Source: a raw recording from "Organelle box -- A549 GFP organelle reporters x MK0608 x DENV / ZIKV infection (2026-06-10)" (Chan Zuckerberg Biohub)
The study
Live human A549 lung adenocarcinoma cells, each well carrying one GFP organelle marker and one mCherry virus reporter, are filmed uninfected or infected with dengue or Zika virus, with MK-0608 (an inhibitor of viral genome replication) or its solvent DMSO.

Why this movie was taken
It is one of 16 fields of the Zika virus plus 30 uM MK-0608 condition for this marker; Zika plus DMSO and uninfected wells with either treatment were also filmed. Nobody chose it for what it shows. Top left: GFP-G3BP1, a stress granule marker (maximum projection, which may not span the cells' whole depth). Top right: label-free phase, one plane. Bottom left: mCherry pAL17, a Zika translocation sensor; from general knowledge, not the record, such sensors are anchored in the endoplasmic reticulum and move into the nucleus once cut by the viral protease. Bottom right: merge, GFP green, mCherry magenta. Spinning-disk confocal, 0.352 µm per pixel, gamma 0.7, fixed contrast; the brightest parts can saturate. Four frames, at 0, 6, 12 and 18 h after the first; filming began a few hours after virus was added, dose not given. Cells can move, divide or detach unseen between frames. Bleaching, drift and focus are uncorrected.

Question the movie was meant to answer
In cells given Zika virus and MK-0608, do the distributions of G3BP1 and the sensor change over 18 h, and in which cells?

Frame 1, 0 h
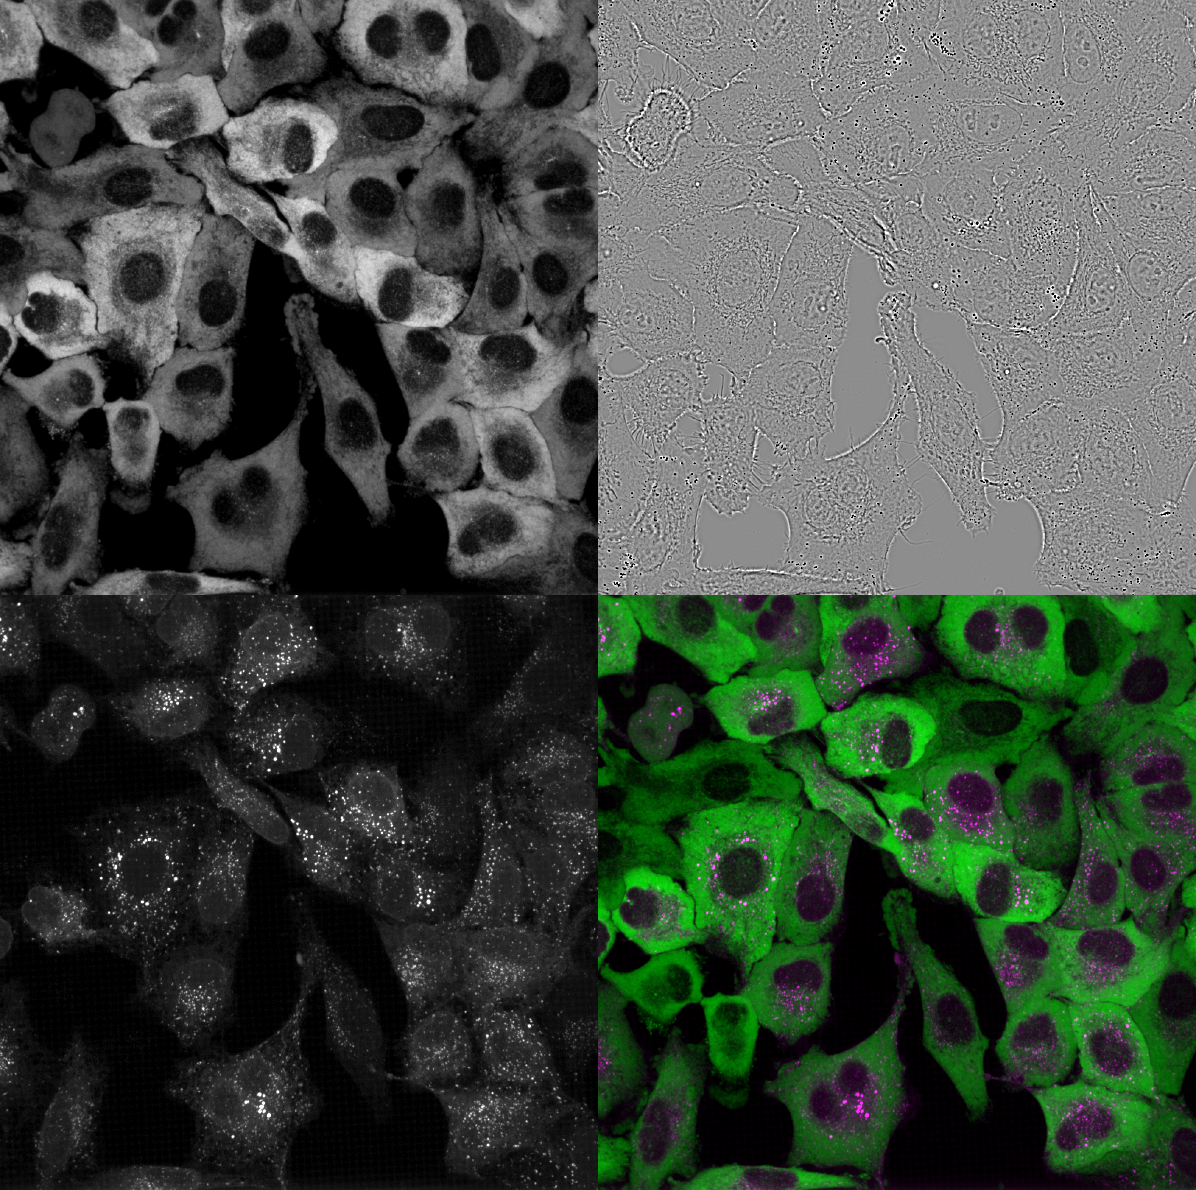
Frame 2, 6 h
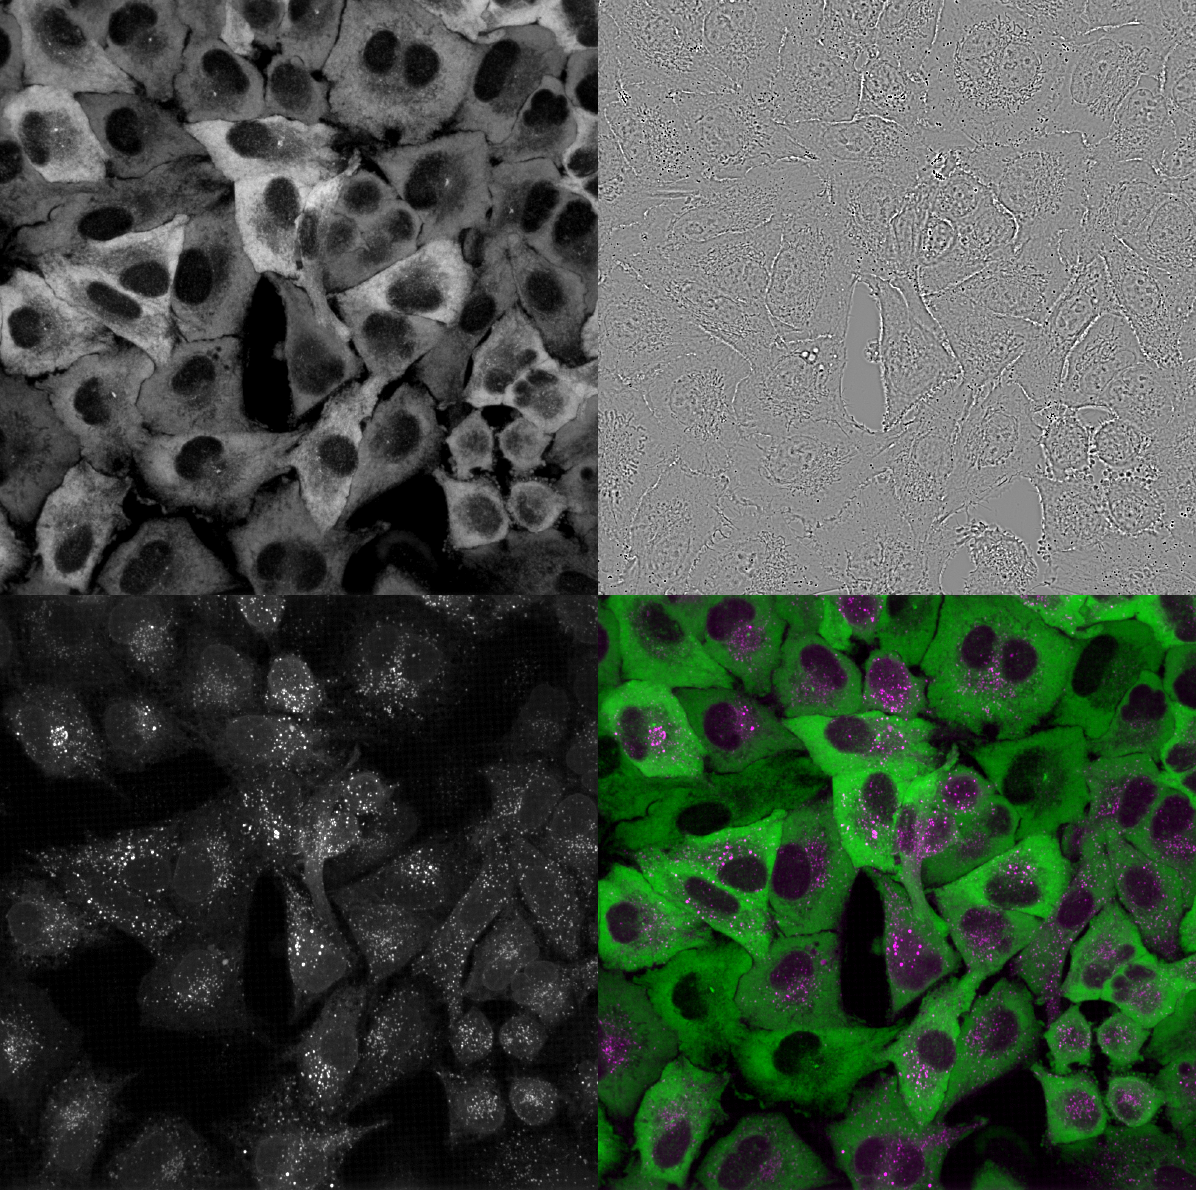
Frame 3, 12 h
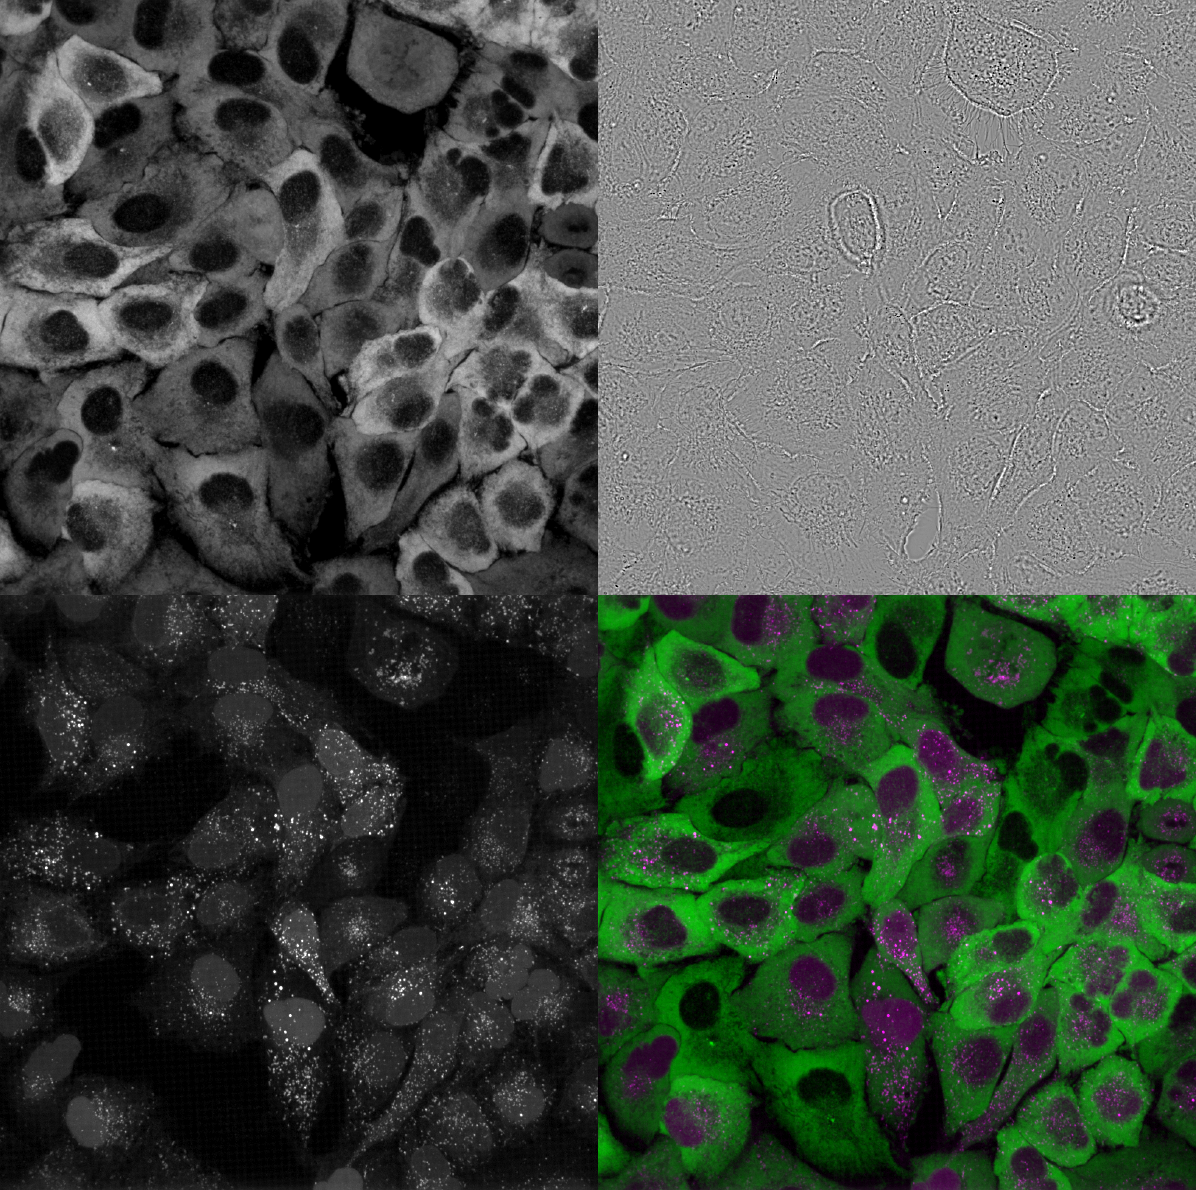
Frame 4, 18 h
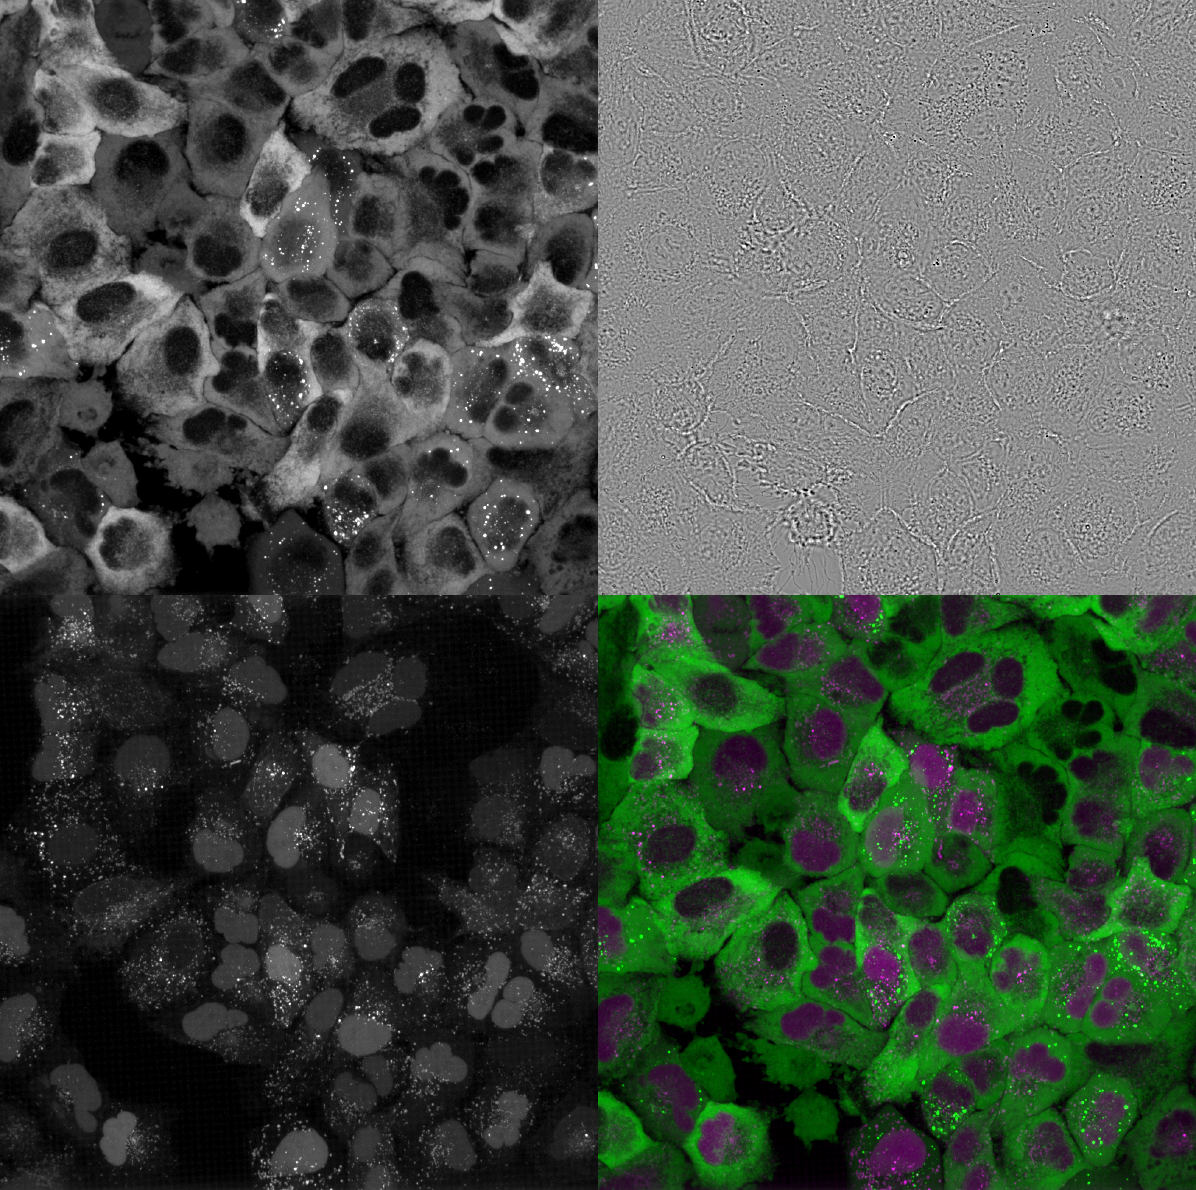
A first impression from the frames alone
Nuclear sensor, then multi-granule G3BP1 condensation, in a subset of cells despite MK-0608. Frames show sensor filling several nuclei by 12 h with G3BP1 still diffuse. At 18 h about fifteen cells carry many round G3BP1 granules, nearly all with sensor-filled nuclei. The earlier notes report that uninfected MK-0608 fields kept diffuse G3BP1 and baseline nuclear sensor. MK-0608 should block genome amplification, so a late, unequal response suggests leaky replication, late drug addition, drug-tolerant virus, or protease made from incoming genomes. The frames cannot separate these.

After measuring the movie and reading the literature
Zika's cell changes appear later under an antiviral
In one well given Zika virus and the replication blocker MK-0608, the infection sensor still entered many nuclei and, by 18 hours, a minority of cells held clumps of the stress protein G3BP1; the infected well without the drug showed the same changes one or two frames (6 to 12 hours) sooner.

The tests that would settle the cause (viral RNA or NS3 per cell, replicate wells, known drug timing, cell tracking) cannot be run on these movies. What follows separates what is seen from what is inferred.

Zika copies its genome on endoplasmic reticulum membranes; its protease should free the sensor to enter the nucleus, and double-stranded RNA can activate PKR and drive G3BP1 into granules (general knowledge). A polymerase block should suppress both.

Seen in D6_4: the sensor ratio rises 1.06, 1.23, 1.57, 2.73 while G3BP1 spots stay at 31-43 to 12 h and reach 253 at 18 h. Of nuclei in granule-bearing cells 13 of 15 exceed the uninfected MK-0608 95th centile, against 15 of 32 others (unblinded). So granule cells are nearly all sensor-positive, but many sensor-positive nuclei have no granules. Pairing is weaker in D6_14 and D6_1 and absent in infected DMSO, where at 12 h granule nuclei were lower.

The control the reader lacked is the infected vehicle field: ratio 2.07 at 6 h and 3.98 at 12 h, spots 90 then 467. By ratio, 3 of 3 MK-0608 fields at 18 h resemble vehicle at 6-8 h; with 6 h frames, the lag is one to two frames. Absolute nuclear sensor and the all-size positive fraction show no such gap at 18 h, so the lag rests on the ratio, the early frames and the granules. Uninfected fields do not rise, though about 10 of 50 uninfected DMSO nuclei pass the ratio cut.

Inferred: incomplete suppression by the drug, about 70%. One well per condition means unequal virus input could make the lag. Incoming-genome protease is unlikely given the late rise; resistance has no support.

Projection and excerpting: the maximum projection can lay one cell's granules over a neighbour's nucleus and inflate or blur pairing, but it applies to every frame and field and cannot by itself make spots only late in infected wells. Gamma and fixed contrast affect ratios approximately. Four frames give population order only; in D6_1 one 12 h cell has granules and a dim nucleus, and that field's spots fall by 18 h.

In print: stress granules in 10% of Zika-infected A549 at 24 h (PMC10830107), p-eIF2alpha after 12 h (PMC10653888), incomplete inhibition by this compound (PMC4862633) and a dengue protease reporter (PMC9640912). The combination under MK-0608 was not found in my searches, but is expected from them.

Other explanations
1. Well-to-well difference in virus input, not drug, makes the lag. Not excluded: one well each. About 17%.
2. Protease from incoming genomes only. For: the sensor needs only protease. Against: ratio at baseline at 0 h, rising to 18 h, granules last; input translation should peak early (inference). About 8%.
3. Late drug addition, a form of incomplete block: the record gives no time; in Vero cells potency is lost only when added after about 10 h. Not testable here.
4. Drug-tolerant virus. No sequence; the response is broad (about 39/57, 39/76 and 28/45 nuclei >1.8 at 18 h). Below 3%.
5. Toxicity, light or crowding. Against: no rise in the one uninfected MK-0608 field. Below 3%.
6. Nature of granules: stress granules or RNase L-dependent bodies, which parental A549 form with poly(I:C). One marker cannot decide.
7. Granules independent of sensor in some cells: in D6_1 at 12 h one cell has many small granules and a dim nucleus (14 units); a similarly placed cell at 18 h has none.

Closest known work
Nearest: PMC10830107 (opened, passages): at 24 h 10% of Zika-infected A549 cells contain stress granules, nearly all p-eIF2alpha positive. Same: granules in a minority of infected A549 cells. Differs: fixed cells, no polymerase inhibitor, no protease sensor.
PMC4862633 (opened, passages): same compound (7DMA) inhibits Zika in Vero cells, dose-dependent and incomplete at 22 uM; no G3BP1, sensor or A549.
PMC10653888 (opened, passages): Zika in A549, p-eIF2alpha after 12 h, peak 24 h, PKR-dependent; no drug or granule imaging in the passages read.
PMC9640912 (opened, passages): protease reporter enters nuclei from about 8 h in dengue-infected U2OS.
PMC6613768 (opened, passages): fewer stress granules in Zika infection and block of arsenite granules; contrasts.
PMC13497286 (opened, passages): live G3BP1-GFP with other viruses; granules form and dissolve.
Left as new: only the combined live readout under MK-0608 and its later timing, in one well.

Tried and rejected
The first nuclear script printed nothing. A top-hat granule count gave 118-268 hits in fields or frames with few or no granules, from cell edges, and was replaced by an isotropic spot test that finds the visible DMSO and 18 h granules. A look-up of the D6_1 granular cell in the automatic table failed (nearest nucleus 72 px away), so only the hand-placed value is used. The hand threshold of 20 units was dropped for uninfected 95th centiles; hand points are 9x9-pixel medians and the centiles come from whole automatic nuclei, so the comparison is approximate. Single-cell tracking was not attempted.

